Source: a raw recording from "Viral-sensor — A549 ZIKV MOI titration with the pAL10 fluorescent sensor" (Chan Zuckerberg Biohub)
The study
Live A549 human lung adenocarcinoma cells carrying a fluorescent Zika-virus sensor were filmed on a Dragonfly confocal, with an uninfected well and wells given Zika virus at MOI 0.2, 1 or 5 (16 fields each).

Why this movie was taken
It is one field of the MOI 5 well (well 04), part of a viral-sensor timelapse collection and not chosen for what it shows. Left: pAL10 sensor fluorescence (GFP readout), white. Right: label-free phase of the same field, one plane. From general knowledge, not the record, such sensors are anchored in the endoplasmic reticulum and are built to move to the nucleus if the viral protease cuts them. 100 frames, 30 min apart, 0 to 49.5 h after the first frame; time since infection is not recorded. 0.412 µm per pixel. Fluorescence is a size-reduced projection that may not span the whole cell depth, at gamma 0.7 and fixed contrast; the brightest parts can saturate. Bleaching, drift and focus are uncorrected. Fields of one well may overlap, so they are not independent replicates.

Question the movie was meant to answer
Do the sensor's brightness and location, and the cells' shape and number, change over time in the MOI 5 well, and if so when and in which cells?

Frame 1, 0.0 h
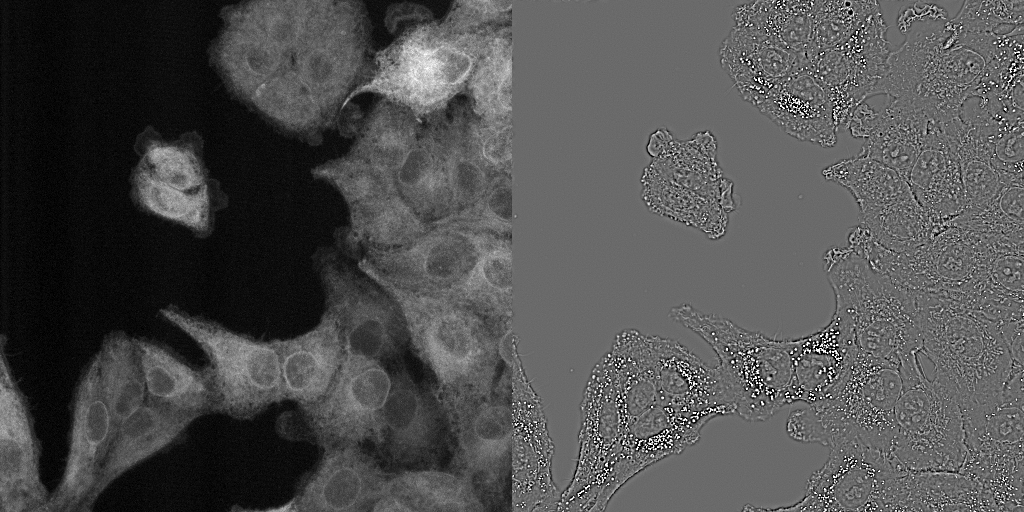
These A549 cells, a lung adenocarcinoma line, carry pAL10, a GFP sensor that probably sits in the endoplasmic reticulum membrane. Zika virus remodels that same membrane into replication sites, and its NS2B-NS3 protease works on its cytosolic face. In sensors of this kind, cutting by the protease frees the fluorescent part to enter the nucleus, so nuclear signal would report viral protease activity in living cells. The experiment asks which cells in this MOI 5 well convert the sensor, when, and whether they then change shape or die.

At this first time point the sensor looks mostly uncut. It fills the cytoplasm in a fine, grainy network and rings many nuclei, as expected for an ER protein because the outer nuclear membrane is continuous with the ER. Nuclear interiors are mostly dimmer than the cytoplasm; their faint signal could be ER above or below the nucleus, or a little free sensor. Brightness differs several-fold between neighbours, probably reflecting unequal expression, so location is a safer readout than brightness alone.

The cells look healthy: they are spread in cohesive islands with thin lamellae and protrusions at free edges, and phase-dense granules, perhaps lipid droplets or vesicles, crowd some cytoplasms. None is clearly rounded up or fragmenting. Exposure time is unknown, so early infection without detectable cleavage remains possible.

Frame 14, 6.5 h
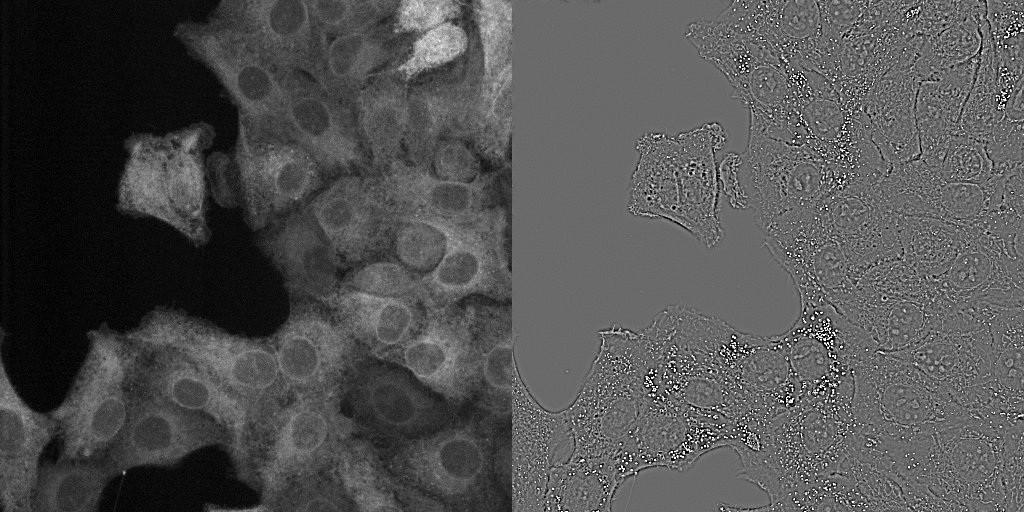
The cells are still growing and closing gaps, with no clear sign of sensor cleavage. The upper island joins the main sheet within about 2-3 h and the cells along the gap interlock, probably by lamellipodial crawling plus division. Near the centre of the sheet, one cell at 5.5 h has a dark, irregular patch inside a ring of sensor, probably condensed chromosomes and spindle excluding ER membrane; by 6.5 h two compact cells lie there, as expected of daughters. The brightest cell rounds into two lobes by 5.5 h and also leaves a bright pair, so rounding here reads as mitosis rather than death.

Most interphase nuclei remain darker than their cytoplasm, many with a crisp rim, so the sensor still appears ER-bound. The even signal in compact new daughters probably reflects thickness, not cleavage. One cell at the sheet's edge gains bright cytoplasmic puncta from about 3-4.5 h, perhaps sensor in lysosomes or clustered ER; the frames cannot link them to infection.

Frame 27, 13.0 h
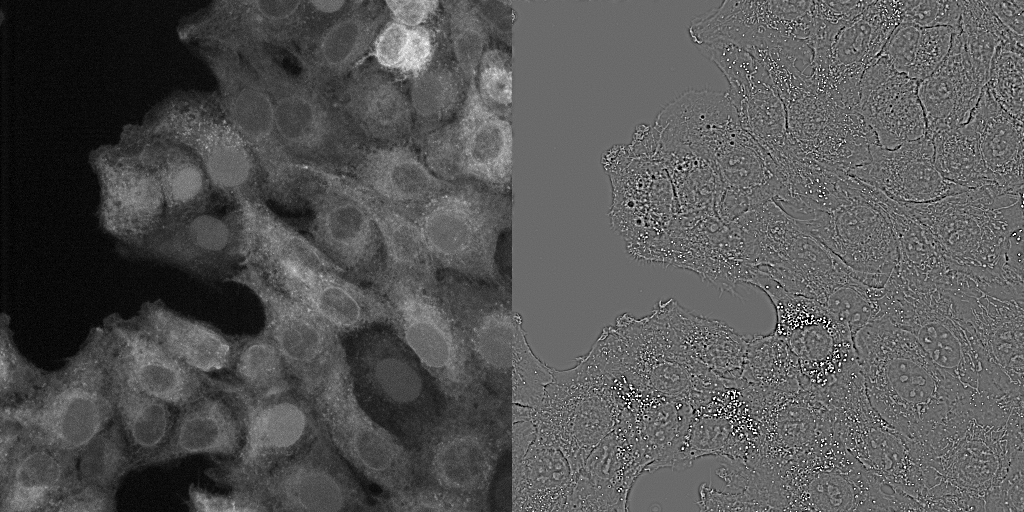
Several cells now appear to be cutting the sensor, the first convincing sign of Zika protease activity in this field. The punctate cell at the sheet's edge, its dim neighbour and the dim cell in the lower sheet have dark nuclei at 10 h. These fill to about cytoplasmic level by 11-12 h and are brighter than the cytoplasm by 12-13 h. A nucleus in the newly attached island and one in the lower sheet also brighten by 12 h. In the dim lower cell the nucleus gains about 60% between 10 and 13 h while its cytoplasm loses about a fifth, so ER-held sensor is probably moving into the nucleus through its pores.

Division is an unlikely cause: the three tracked cells keep intact nuclei, whereas a cell that rounds up at 8.5 h gives two daughters whose nuclei stay dark through 13 h. Many neighbours also remain unconverted, so onset is unequal, probably reflecting differences in viral entry or replication. Converting cells stay spread, so cleavage here precedes any visible damage. The puncta do not mark infection by themselves, because uninfected cells carrying this sensor also form them.

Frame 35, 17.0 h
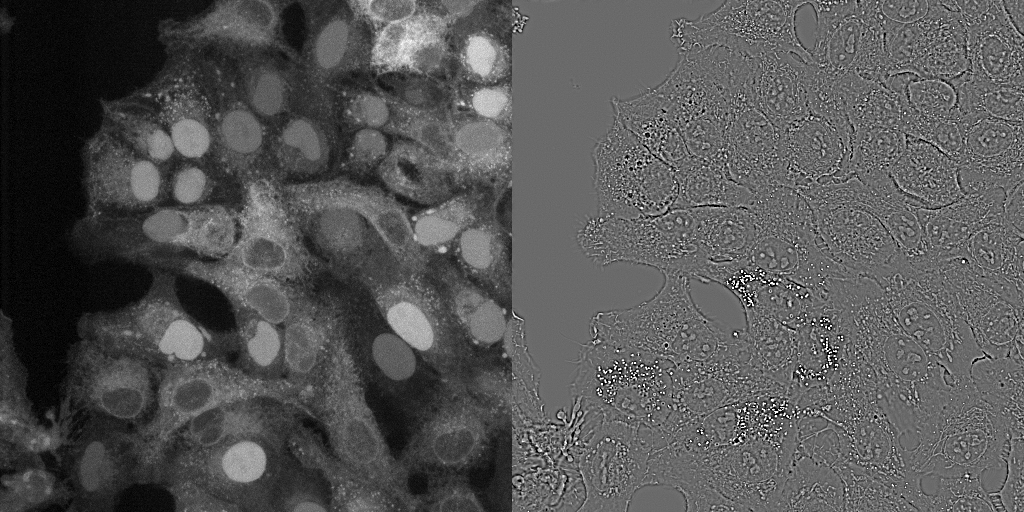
Sensor cutting has spread from a few cells to much of the field. Next to the dim converted cell, a neighbour's nucleus draws level with its cytoplasm by 13-13.5 h, clearly outshines it by 14.5-15 h and has about doubled by 17 h, while the cytoplasm stays level. A rise confined to the nucleus argues for import of cut sensor rather than increased expression alone. Other cells, including the brightest, keep dark, rimmed nuclei, so onset remains staggered.

Conversion does not stop division. One cell right of centre enters mitosis at 13.5 h, and its two daughters' nuclei fill by 15.5 h and brighten further. In the punctate group, a converted nucleus blurs at 14.5 h and two small bright nuclei follow, probably division with freed GFP re-entering the daughters. At the lower sheet's edge, a converting nucleus gives up its GFP to the cytoplasm by 16 h around a dark centre; by 17 h two ragged, blebbing bodies lie there, probably daughters at mitotic exit rather than a damaged cell.

Some bright nuclei become notched by 17 h, perhaps pressed by replication membranes, which cluster on one side of the nucleus in Zika-infected A549 cells [PMC13288479].

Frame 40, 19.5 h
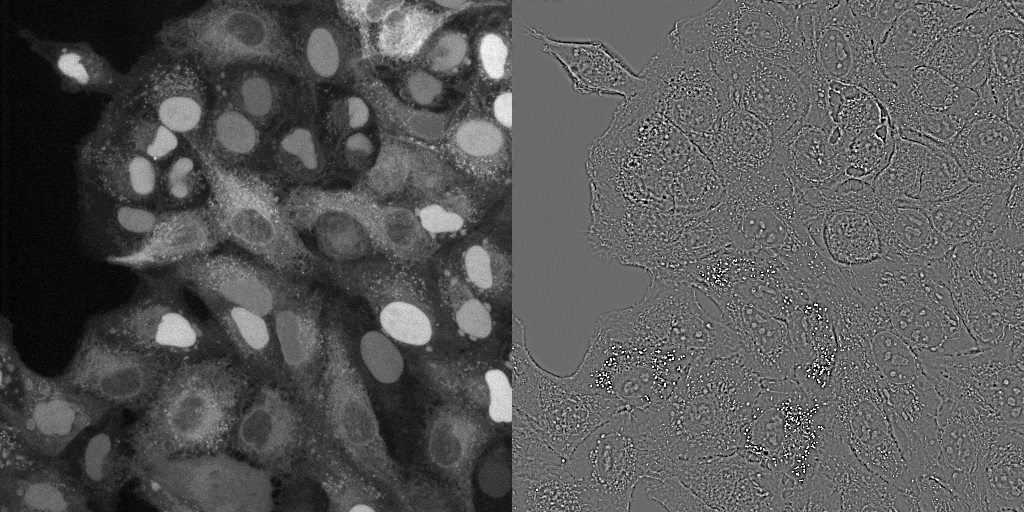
More cells are cutting the sensor, and cells that converted earlier now show stronger nuclear distortion. Beside the closing gap, one rimmed nucleus outshines its cytoplasm by about 18-18.5 h and its neighbour's by 19-19.5 h. Other cells, including the brightest, keep dark nuclei, so conversion remains asynchronous. An elongated cell with a bright nucleus crawls in at 18 h and reaches the sheet by 19.5 h, so conversion has not stopped its movement.

In the punctate group, nuclei become angular or deeply lobed. The paired daughters near the upper sheet acquire flattened nuclear faces beside dark cytoplasm, while their phase outline turns ragged from about 18.5 h. Expanding replication membranes or vacuoles probably press on these nuclei, though neither is resolved.

A converted nucleus in the lower sheet disappears between 19 and 19.5 h as signal spreads through its cell. Nuclear-envelope breakdown at mitosis or rupture could release soluble GFP this quickly.

The two ragged bodies at the lower edge complete their division: both have respread by 17.5 h, and GFP refills both nuclei by 18-18.5 h.

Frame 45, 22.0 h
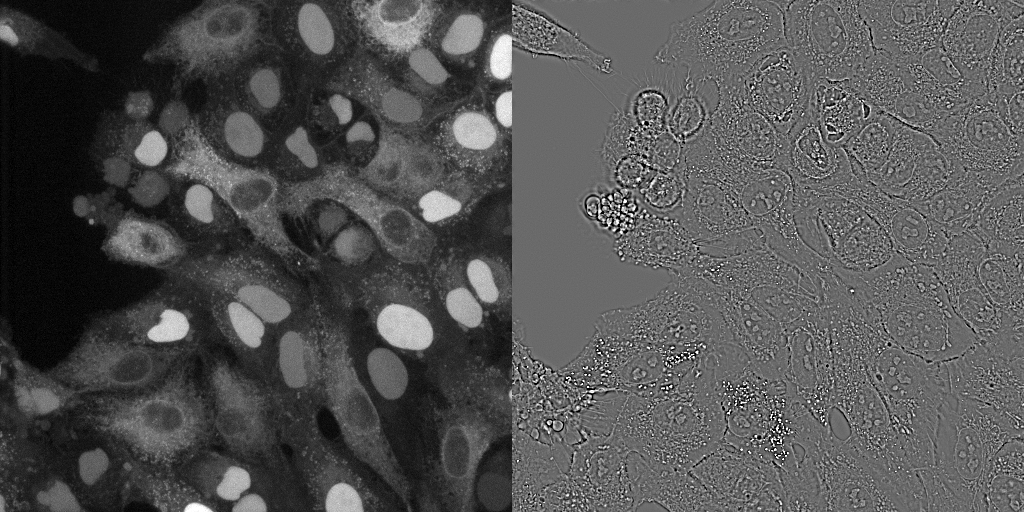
Converted cells are still dividing, but one now appears to die. In the punctate group, two nuclei vanish between 20.5 and 21 h as freed GFP spreads through their cells. Both cells round up by 21.5 h and become paired round bodies by 22 h, as expected of envelope breakdown followed by cytokinesis. Their neighbour takes another path: its nucleus is intact at 21 h, but by 21.5 h the cell has collapsed into a blebbing cluster with only faint GFP fragments. This looks apoptotic; that infection triggered it is likely but unproven.

The lower-sheet nucleus lost at 19.5 h is now explained by mitosis rather than rupture: the cell contracts at 20 h, splits, and two bright nuclei reappear by 21 h, so freed GFP is re-imported after each division. A central cell also divides at about 20 h, and its daughters' nuclei fill within 2 h.

The paired daughters near the upper sheet stay distorted yet intact, and the brightest cell's nucleus remains dark.

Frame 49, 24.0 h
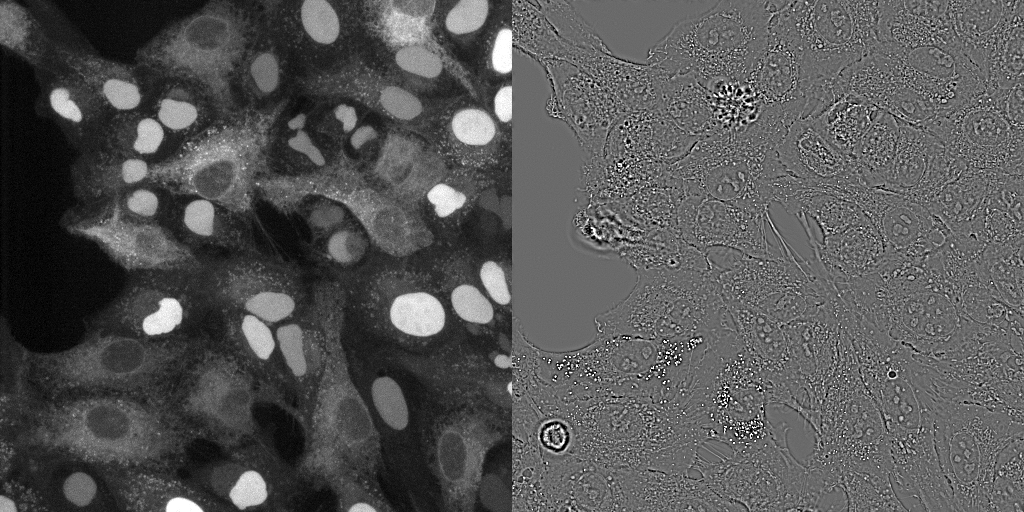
More converted cells die over this interval, while others complete division. In the upper sheet, a well-spread converted cell with a smooth nucleus at 22 h has a shrunken, wrinkled nucleus and a blebbing body by 22.5 h. Its nuclear GFP is nearly gone by 23 h, but the clumped remains persist. Loss this fast points to breakdown of the nuclear envelope and then leakage through a failing plasma membrane, so this may be apoptosis moving into lysis. A converted cell at the lower free edge likewise blebs, loses its signal and shrinks to a round remnant by 23.5-24 h. Viral cause is likely, but the uninfected well is needed to judge it.

The paired round bodies in the punctate group respread, and GFP refills four daughter nuclei: the upper pair by 22.5 h, the lower pair by about 23-23.5 h. This confirms two completed divisions. The elongated converted cell also crawls into the sheet. Several bright, grainy neighbours keep dark nuclei, so they remain largely unconverted.

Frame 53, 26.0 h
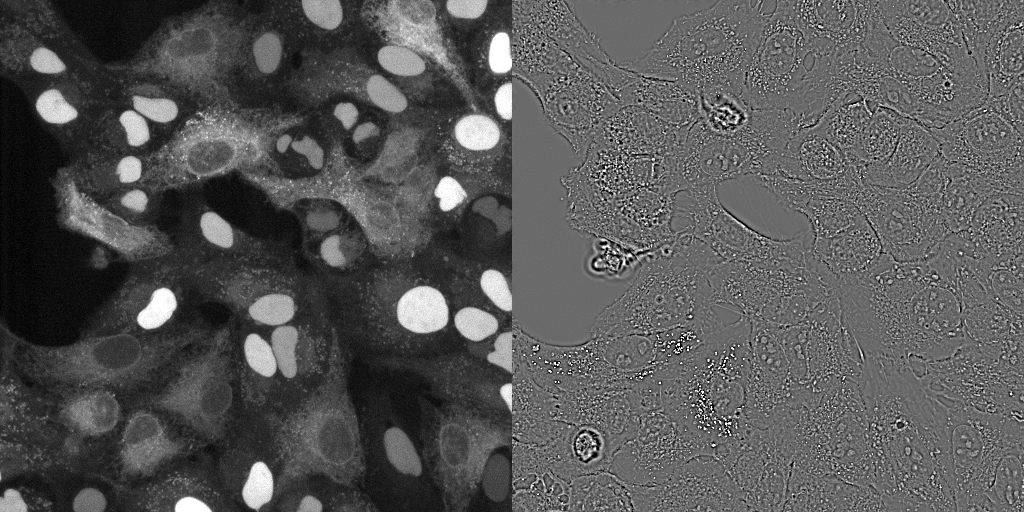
Uncut and converted cells now behave differently side by side. In the lower-left sheet, a cell with a dark nucleus shows a dark, irregular patch at 25 h, probably condensed chromosomes excluding ER, and becomes two compact cells by 25.5 h. Their nuclei are rimmed and no brighter than the cytoplasm at 26 h, so this division yields no convincing nuclear GFP, unlike divisions of converted cells.

Beside the punctate group, the bright, grainy cell's nucleus loses contrast with its cytoplasm by 25.5-26 h. This may be the start of cleavage, but overlying ER is possible. Among the converted daughters, the lower small nucleus shrinks and becomes pointed, consistent with continuing compression, while another converted cell migrates toward the upper free edge.

The gap near the centre widens as fine connecting strands disappear, suggesting lost adhesion or cells pulling apart. No new death is clear; the upper and edge corpses only compact further.

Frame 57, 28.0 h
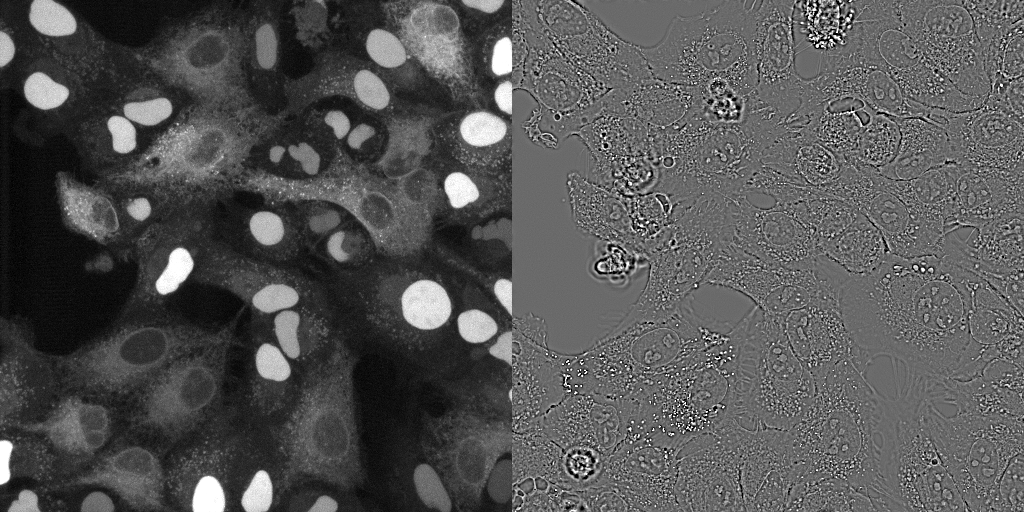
Two more converted cells die, and nuclear GFP vanishes within one 30-min step in each. At the field's upper edge, a converted cell still has a bright nucleus at 27 h but is a blebbing, rounded body with only faint GFP by 27.5 h. In the punctate group, one lower daughter's nucleus shrinks and notches over 27-27.5 h; by 28 h its nuclear GFP is gone and its body is blebbing. Nuclear distortion and shrinkage therefore preceded death in this cell, probably by apoptosis with leakage of soluble GFP. Its sibling's small nucleus persists, so death is not synchronous.

The grainy edge cell beside this group shows a clear dark, rimmed nucleus again by 27-28 h; its earlier loss of contrast was therefore probably overlying ER, not cleavage. The grainy neighbour's nucleus likewise blurs at 27.5 h and returns by 28 h.

Conversion still permits migration: a converted cell moves into the central gap, largely closing it by 28 h, while another opening enlarges behind it.

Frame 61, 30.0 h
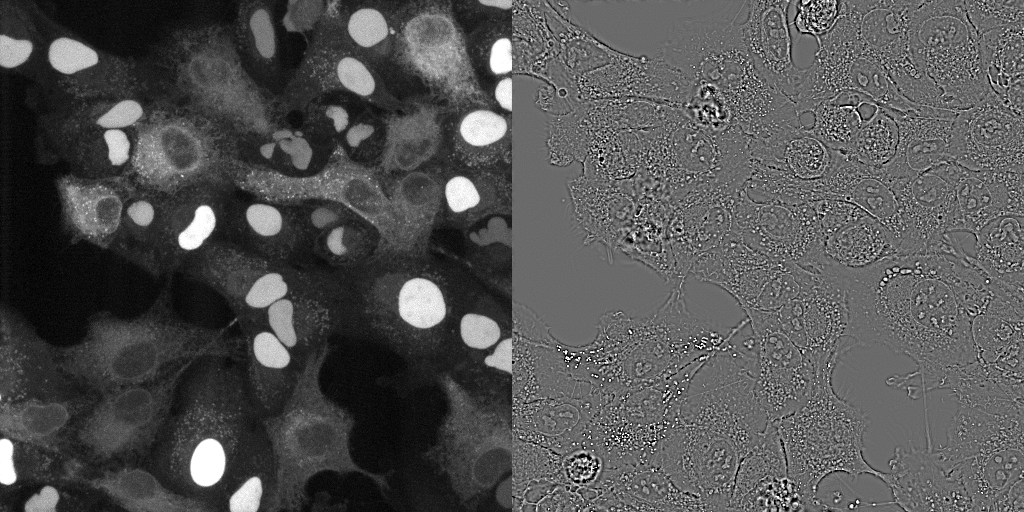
The sheet is losing cohesion by cell movement and contraction rather than by new deaths within it. The opening at lower right widens sharply from 28.5 to 30 h. The uncut cell beside it retracts into smooth concave edges with pointed corners and a strand still spans the space, as expected when tension outpulls adhesion. A moderately bright nucleus near this opening leaves view by 29 h, probably by migration, though death is not excluded. The converted cell that had been closing the central gap crawls away, and its trailing end thins to a strand by 29.5 h. Another converted cell spreads upward from the lower edge, so cleaved sensor still coexists with motility.

The two grainy cells beside the punctate group keep dark, rimmed nuclei despite bright puncta, so puncta and sensor cutting are separate features. Some dim cells lose nuclear contrast, but no new conversion is clear. The dead daughter's last GFP fragment is gone by 28.5 h, while its sibling's nucleus persists. A granular, rounded body appears at the lower edge at 30 h; its origin is unclear.

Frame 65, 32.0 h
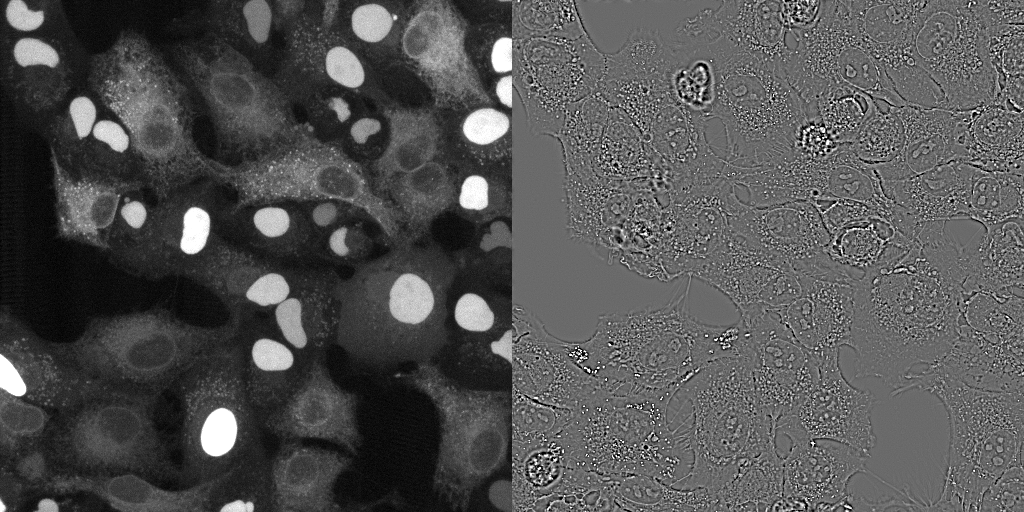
Division of an uncut cell and death of a converted one occur close together. The uncut cell beside the lower-right opening rounds up with a dark central patch by 30.5 h and becomes two daughters by 31 h; these respread with rimmed nuclei no brighter than the cytoplasm, again showing that division alone does not fill nuclei. Its retraction up to 30 h was therefore probably at least partly premitotic rounding, not only the tension suggested earlier.

Next to the elongated grainy cell, a converted cell's lobed nucleus shrinks at 30.5 h and loses its GFP by 31 h, leaving a blebbing body, so deformation again precedes probable apoptosis. A neighbour's nucleus stays crescent-shaped around a round, dark compartment, which supports compression by vacuoles or replication membranes.

The large converted cell's cytoplasm brightens evenly between 31.5 and 32 h as its edges draw in, though its nucleus stays bright. A partial nuclear leak from early envelope breakdown or rupture is likely, but mitosis and death cannot yet be distinguished.

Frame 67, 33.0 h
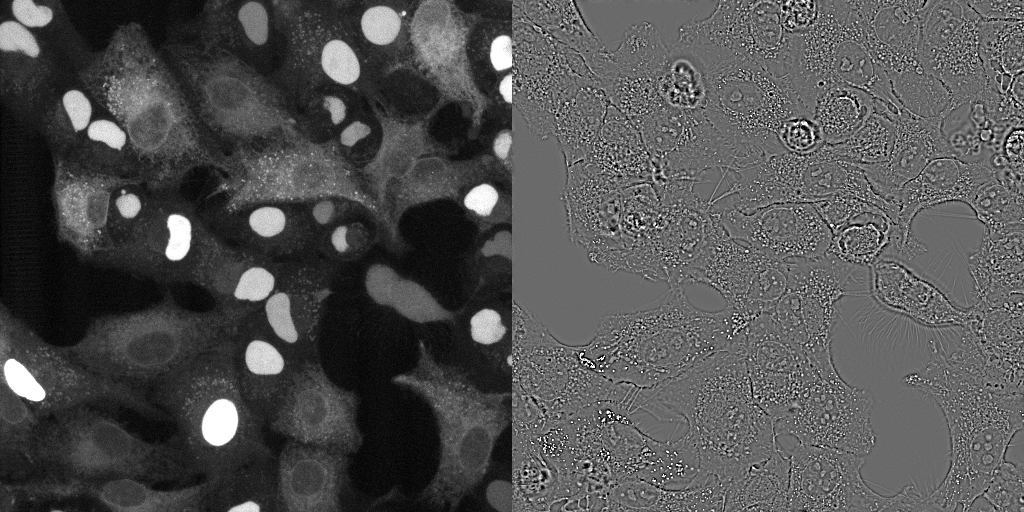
The large converted cell is probably entering mitosis, which favours envelope breakdown over death for the leak noted at 32 h. By 32.5 h its nucleus has vanished, and freed GFP fills a contracted, concave body evenly. By 33 h it is a thick, smooth spindle with fine retraction fibres fanning over the ground it left. It keeps its GFP and does not bleb, so the plasma membrane is probably intact, unlike in the cells that lost their signal. Daughters with refilled nuclei would confirm division; none are visible yet. Its withdrawal opens gaps on both sides, so this loss of sheet coverage is contraction, not cell loss.

At the right edge, a converted cell spread at 32.5 h has pulled back by 33 h, leaving a dark gap and bleb-like vesicles beside a rounded body. A smaller bright nuclear signal remains at the border, so early apoptosis is likely but not certain.

The crescent-shaped nucleus persists, so severe compression can be tolerated for hours.

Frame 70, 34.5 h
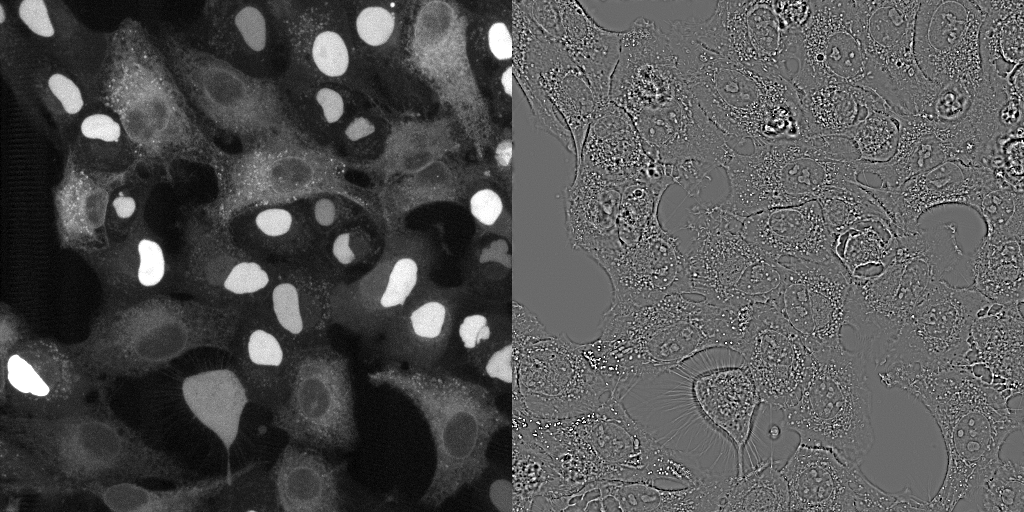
The large converted cell has completed mitosis, confirming that its leak at 32 h was envelope breakdown rather than death. By 33.5 h two spread daughters replace the spindle-shaped body, with nuclei already brighter than their cytoplasm. Over the next hour their nuclei brighten as the cytoplasm dims, so the rebuilt nuclei are probably re-importing and retaining freed GFP. The daughters also spread back over the ground the parent had left, partly refilling that opening.

The converted cell in the lower sheet now starts the same sequence. Its nucleus is sharply bright at 33.5 h; by 34 h it has dimmed but remains outlined while GFP floods the cytoplasm, and by 34.5 h no nucleus is visible in a contracted, unblebbed body fringed with retraction fibres. The envelope probably became leaky before fully disassembling. Mitosis is therefore likely, though daughters are needed to prove it.

Near the right edge, another converted nucleus becomes deeply notched, while the crescent-shaped nucleus and uncut grainy cells show no new conversion or death.

